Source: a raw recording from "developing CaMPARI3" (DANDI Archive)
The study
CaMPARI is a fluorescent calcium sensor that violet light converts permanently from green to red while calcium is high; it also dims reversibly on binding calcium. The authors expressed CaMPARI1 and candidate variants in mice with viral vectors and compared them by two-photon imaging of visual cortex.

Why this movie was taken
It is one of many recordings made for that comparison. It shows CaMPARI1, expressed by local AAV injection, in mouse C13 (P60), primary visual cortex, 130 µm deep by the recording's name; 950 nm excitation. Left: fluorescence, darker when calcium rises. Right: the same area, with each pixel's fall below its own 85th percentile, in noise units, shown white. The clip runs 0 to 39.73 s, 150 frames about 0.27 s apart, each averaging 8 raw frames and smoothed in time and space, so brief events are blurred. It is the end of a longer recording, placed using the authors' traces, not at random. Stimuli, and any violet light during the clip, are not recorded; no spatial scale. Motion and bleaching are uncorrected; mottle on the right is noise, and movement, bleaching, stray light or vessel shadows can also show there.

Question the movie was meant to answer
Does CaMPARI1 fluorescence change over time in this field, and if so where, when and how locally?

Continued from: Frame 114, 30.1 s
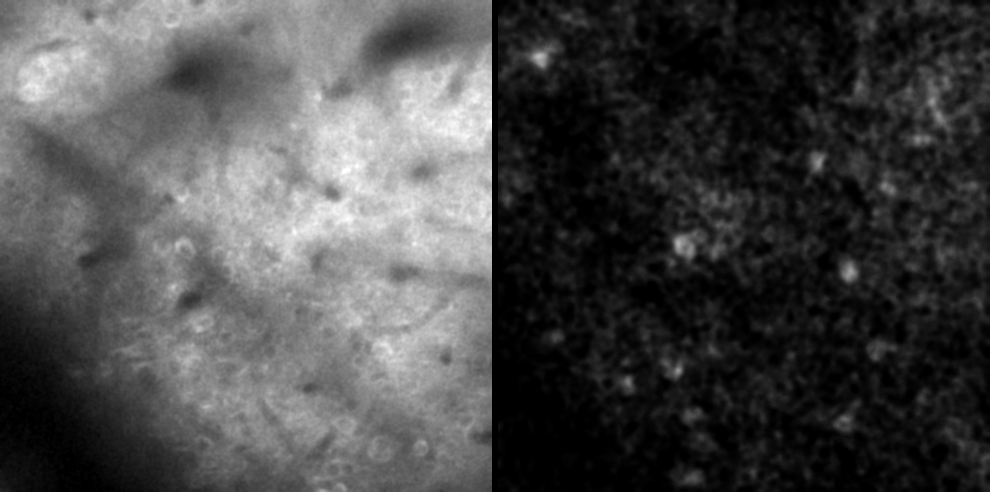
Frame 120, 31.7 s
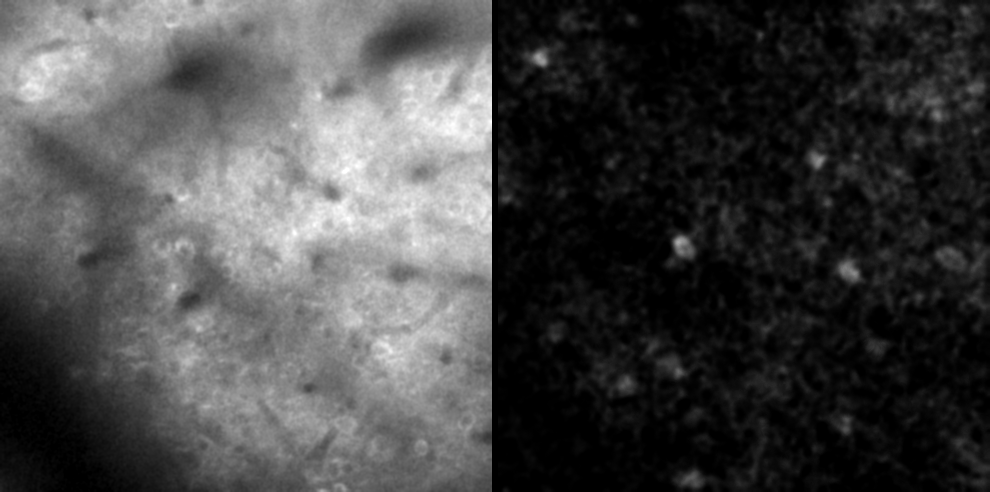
Calcium keeps falling in the shared neuropil while several individual cells stay loaded, so the drive that recruited them has probably waned faster than their own signals. The patch beside the labelled soma left of centre thins steadily from 30.1 s and is faint by 31.7 s, yet the soma itself stays dimmed as a compact ring. Two probable cells right of centre also persist, weakening only slightly near the end. Continued spiking or slow calcium release by CaMPARI1 could hold them there. A small spot between these cells and the right margin fades by about 30.9 s, and the upper-left site declines more gradually.

Against this trend, a weak oval ring near the right margin emerges around 31.2 to 31.5 s and is clearer by 31.7 s. It could be a newly active soma, but no labelled ring clearly matches it. Upper-right neuropil stays patchy, perhaps from local input. The left-of-centre soma reaches its deepest dimming near 31.5 s, about 12% below its surroundings, and its labelled rim is correspondingly less complete. Other labelled outlines do not lose contrast, so calcium explains this better than a focus shift.

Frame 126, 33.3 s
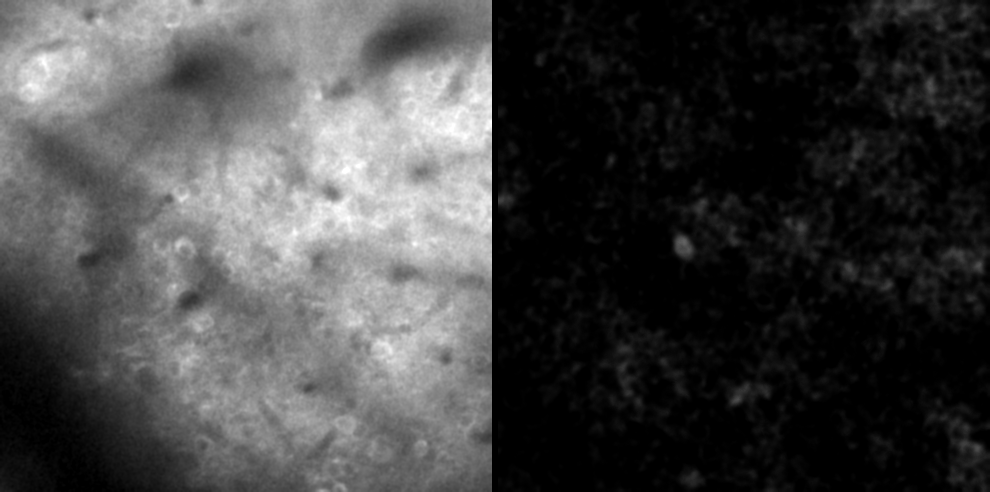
Most of the recruited neurons now return toward low calcium, as expected if their spiking has slowed and pumps and exchangers, paced partly by CaMPARI1's slow calcium release, clear what entered. The neuropil falls with them, from about 2.8 to 1.7% dimming. The cells do not recover together: the upper of the two probable cells right of centre and the upper-left site fall to about half by 32.5 s and are faint by 33.3 s, as is the lower-left group, whereas the other cell right of centre holds until about 32.5 s and has lost roughly half its dimming by 33.3 s. The oval near the right margin dissolves into diffuse dimming by about 32.5 s, so it was brief and remains a doubtful soma.

The labelled soma left of centre outlasts them as a weaker ring, still about 9% below its surroundings. Its labelled rim is more complete again, consistent with partial sensor recovery.

Weak patches persist in the right-hand neuropil, and small spots emerge near the centre and below it from about 32.5 s. Local input may continue there, but these are too faint to call active cells.

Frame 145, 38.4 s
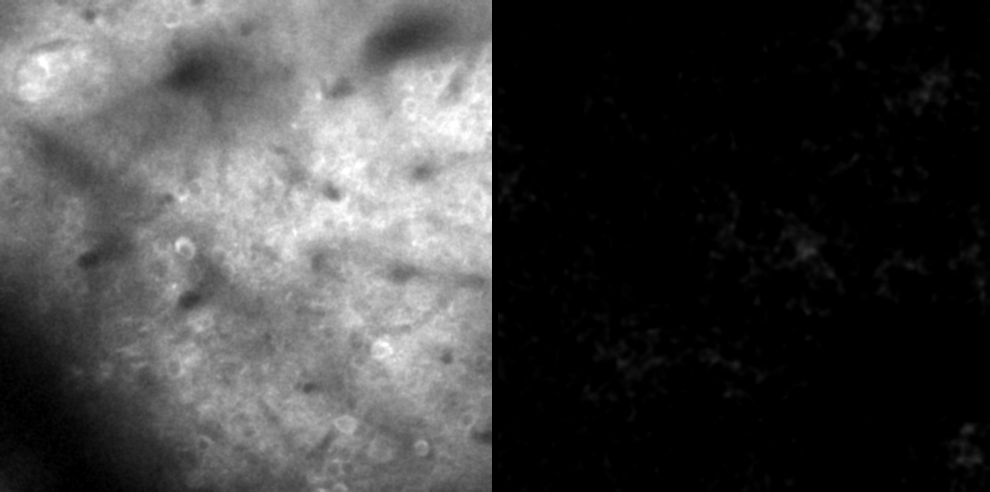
The population returns to low calcium after one more weak shared rise, leaving the field about as quiet as in the earlier lulls. The labelled soma left of centre recovers slowly throughout: about 7.5% below its surroundings at 34.1 s, 4% at 36 s and 2% at 38.4 s, while its labelled rim brightens. Like the lower right cell earlier, it thus dims and regains brightness in place. It loses half its signal in about 3.5 s, close to the 2.4 s half-time of calcium release from purified CaMPARI1 (PMC6202339), so the sensor may set much of this pace.

As this cell recovers, neuropil dimming grows to a peak of about 2% near 36.0 s, strongest at the upper right, then subsides by 37.6 s. One probable cell right of centre, active in the previous waves, dims again weakly around 35.7 to 36.5 s, and a spot near the centre does too, but few other cells join. This wave probably reflects weak synaptic input that drove little local spiking.

Faint patches remain near the centre, at the upper right and near the lower right margin. Local input could sustain them, but the central and lower right ones lie near dark, probably vascular structures, so blood flow or movement could contribute.

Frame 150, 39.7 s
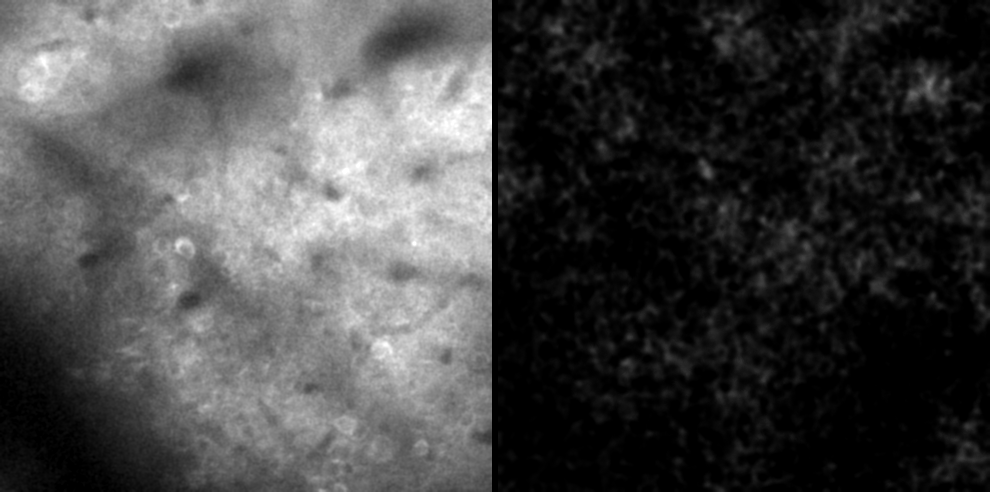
Another rise in neuropil calcium may be starting as the clip ends, with no labelled soma clearly recruited. Faint dimming begins to spread by 38.9 s and grows through 39.7 s, when the field is about 2.5% dimmer than at 38.4 s, strong in the upper-right neuropil that also led the wave peaking near 36 s. Renewed synaptic input to the same axons and dendrites would explain that repeat. The rise also comes about 12 s after the last large wave began, the spacing between the earlier large waves, as a regularly timed drive would give. Two spots smaller than a soma, above the centre and toward the right margin, could be pieces of dendrite. The labelled soma left of centre keeps its bright rim and shows no matching dimming ring, and the tissue around the bright lower right cell stays quiet.

The fine-grained part is doubtful: the fluorescence turns grainier in the last frames, probably because temporal smoothing has fewer frames at the clip's edge. The same effect may explain the mottle I noted at 0.0 s. Graininess would not lower the average brightness, so the shared part is more credible. Without a recovery to follow, this rise is weaker evidence for calcium than the earlier reversals in single labelled somata.

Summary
Neurons in visual cortex, probably upper layer 2/3, fill their cytoplasm with CaMPARI1. The sensor dims when spikes or synaptic input let calcium in, and brightens as pumps and exchangers clear it and the sensor releases it slowly. Neuropil, the mesh of axons and dendrites, dimmed by about 4 to 5% in three waves, each lasting roughly 4.5 to 5 s: 3.7 to 8.2 s, 15.9 to 20.4 s and 27.3 to 32.3 s. A weaker one, about 2%, peaked near 36.0 s, and another rise began after 38.4 s. Shared synaptic input would explain these.

In the first three waves, compact sites, probably somata, joined, dimmed by 8 to 14%, and usually trailed the neuropil by up to 2 s. The lower right soma dimmed from about 4.8 to 8.3 s, strongly again from 16.5 to 20.8 s, and weakly near 30 s. The labelled soma left of centre dimmed from about 27.7 s, was deepest near 31.5 s and had recovered by about 38.9 s. Between waves, near 12.8, 24.3 to 25.1 and 38.4 s, the tissue returned to its starting brightness. Spiking itself was not measured.

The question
Largely answered for reversible change. CaMPARI1 fluorescence does change here, reversibly and at soma scale. The best evidence is labelled somata whose rims lose brightness where dimming appears, then regain it: lower right, left of centre, and one near the lower right margin that dimmed alone around 23 s. A fainter labelled ring in the right-hand neuropil darkened only in the second wave, and a bright upper-left structure was lost and returned in all three. Local changes last roughly two to several seconds.

Baseline brightness in the lulls is unchanged within about 1%, so bleaching is not the cause. Tissue movement was tiny, and inactive labelled cells kept their contrast within about 2%, so movement or focus cannot produce the single-cell events. The neuropil waves are less certain, because brightness or blood volume could add to them. Spike numbers and photoconversion cannot be read from this clip.

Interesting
The large waves are about 12 s apart, and the rise at the end comes on the same beat. A second recording of this animal, slightly shallower, shows similar waves 12 s apart and at nearly the same point in the cycle counted from its start. This suggests an external timer rather than arousal. Related CaMPARI1 work in visual cortex showed drifting gratings for 4 s with 4 or 8 s of grey between them (PMC9871923), and 4 s plus 8 s would fit. Moderately sure of the timing, but the stimulus is a guess, and the 36 s wave falls off the beat. Stimulus logs, with an unlabelled control for blood and motion, would test it.

Each wave draws on an overlapping but different set of cells. The upper-left site, the lower right soma and a probable cell right of centre join all three; the right-hand cell joins only the second; the soma left of centre is strong only in the third. If each wave is a different grating direction, direction tuning would explain this; a recurrent ensemble is the alternative. Motion-corrected traces over the full recording, sorted by stimulus, would tell. Moderately sure of the membership, unsure of the cause.

Somata often recover slightly after the neuropil. Spiking may outlast shared input, or a larger somatic load may clear more slowly; CaMPARI1 itself releases calcium with a half-time near 2.4 s as purified protein (PMC6202339). Moderately sure of the pattern, unsure of the cause. Cell-attached recording during imaging, with a faster calcium indicator for comparison, would tell.

